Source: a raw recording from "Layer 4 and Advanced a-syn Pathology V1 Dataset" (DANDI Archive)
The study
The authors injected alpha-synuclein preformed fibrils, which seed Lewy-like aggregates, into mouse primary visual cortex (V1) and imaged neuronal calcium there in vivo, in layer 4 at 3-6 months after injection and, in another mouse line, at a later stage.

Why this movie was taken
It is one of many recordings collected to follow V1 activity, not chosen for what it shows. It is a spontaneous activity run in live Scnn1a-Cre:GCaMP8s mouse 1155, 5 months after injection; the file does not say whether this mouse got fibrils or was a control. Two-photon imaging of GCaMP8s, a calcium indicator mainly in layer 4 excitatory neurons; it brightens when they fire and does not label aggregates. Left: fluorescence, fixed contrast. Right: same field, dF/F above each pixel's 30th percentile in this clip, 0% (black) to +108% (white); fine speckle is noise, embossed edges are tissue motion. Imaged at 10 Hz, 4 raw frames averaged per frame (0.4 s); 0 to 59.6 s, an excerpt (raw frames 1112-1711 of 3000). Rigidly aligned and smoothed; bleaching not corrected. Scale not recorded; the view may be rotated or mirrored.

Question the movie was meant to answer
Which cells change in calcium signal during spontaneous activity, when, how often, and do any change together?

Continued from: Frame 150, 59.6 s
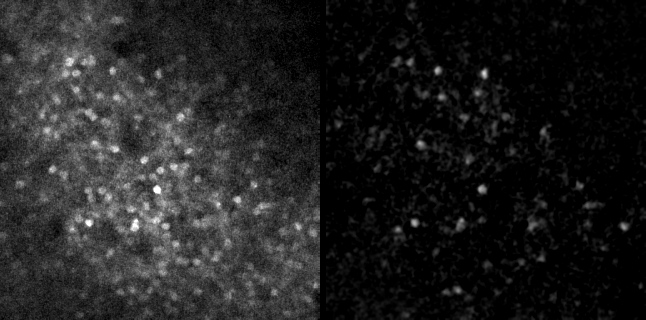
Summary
Layer 4 excitatory neurons spike when thalamic and recurrent excitation outweighs inhibition. Calcium then enters and GCaMP8s brightens, fading as firing slows and calcium is cleared. In this movie activity stays sparse and keeps changing hands: of about 100 neurons with a clear transient, typically seven are strongly active at once and never more than fifteen. Upper-group cells dominate at 0 to 2 s and central-cluster cells join them at 4 to 10.4 s. Upper neurons restart almost together at 13.6 to 14.0 s, build at different rates and drop out separately by 19.6 s. By 23.2 s most of the cluster is near baseline. The nearest thing to a joint event starts at 27.6 to 28.4 s in the upper group, but its cells stop at different times by 33.6 s. After a brief lull, separated cells start together at 37.2 to 37.6 s. Strong, often sustained firing then passes between cluster and lower-left neurons from 40 to 58 s. Diffuse signal swings by up to about a tenth in near-equal proportion across the field; coherent neuropil activity could do this, as in other V1 recordings (PMC5519560), but whole-field optical effects are not excluded. It also declines by roughly a tenth over the minute.

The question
Largely, yes. Which cells change and when is clear for the strong transients: compare the upper pair at 0.0 s, upper and cluster cells at 11.2 s, far-right cells at 33.6 s, the upper-left edge cell at 41.2 s and the new upper cell at 59.6 s. Abrupt rises number about two per neuron per minute, ranging from none to seven. A neuron's longest episode above half its peak usually lasts 2.4 to 4.8 s, and at most about 12 s. Some cells repeat; the lower-left neuron at 41.2 s peaks again at 44.8 and 54.4 s. Some do change together: abrupt rises cluster in time somewhat more than in time-shuffled traces, although no single moment exceeds the largest shuffled coincidence. Synchrony is therefore weak and partial. Effects of synuclein cannot be judged; elsewhere, fibril-seeded cortex showed raised spontaneous activity and synchrony (PMC8643497), but this mouse's treatment is unknown.

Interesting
First, three separated neurons, two right of the central cluster and one at its lower left, change together repeatedly: they dip at 14.0 s, rise over 34.0 to 34.8 s and jump at 42.8 s, and the right-hand pair also jumps at 38.4 s. Their frame-to-frame changes correlate at 0.4 to 0.5 with no lag, which shuffling did not reproduce for this trio, yet each also fires alone. Two cluster neurons active at 4 to 11.2 s likewise return together at 41.2 s. Partly shared input or a loose ensemble could explain this. Confidence is moderate that they covary, low for the cause, since some cells were picked after seeing the traces; the remaining frames of the recording would test it.

Second, starts look better aligned than ends, but falls also cluster weakly beyond chance. Slow decay of calcium signals blurs endings, so the apparent difference may not be biological. Pupil and locomotion recording with faster imaging, or silencing thalamic input, could separate arousal, thalamic and local causes.

Third, some neurons hold high calcium for seconds, such as the lower-left cell from 54.4 to about 57 s. Sustained firing is likely; impaired clearance is possible, but transient kinetics were unchanged in another fibril-seeded cortex (PMC8643497), and similarly long episodes occur in another mouse of unknown treatment here. Targeted electrophysiology with imaging would decide, and post-hoc aggregate staining in identified treated and control mice could test any link to pathology.

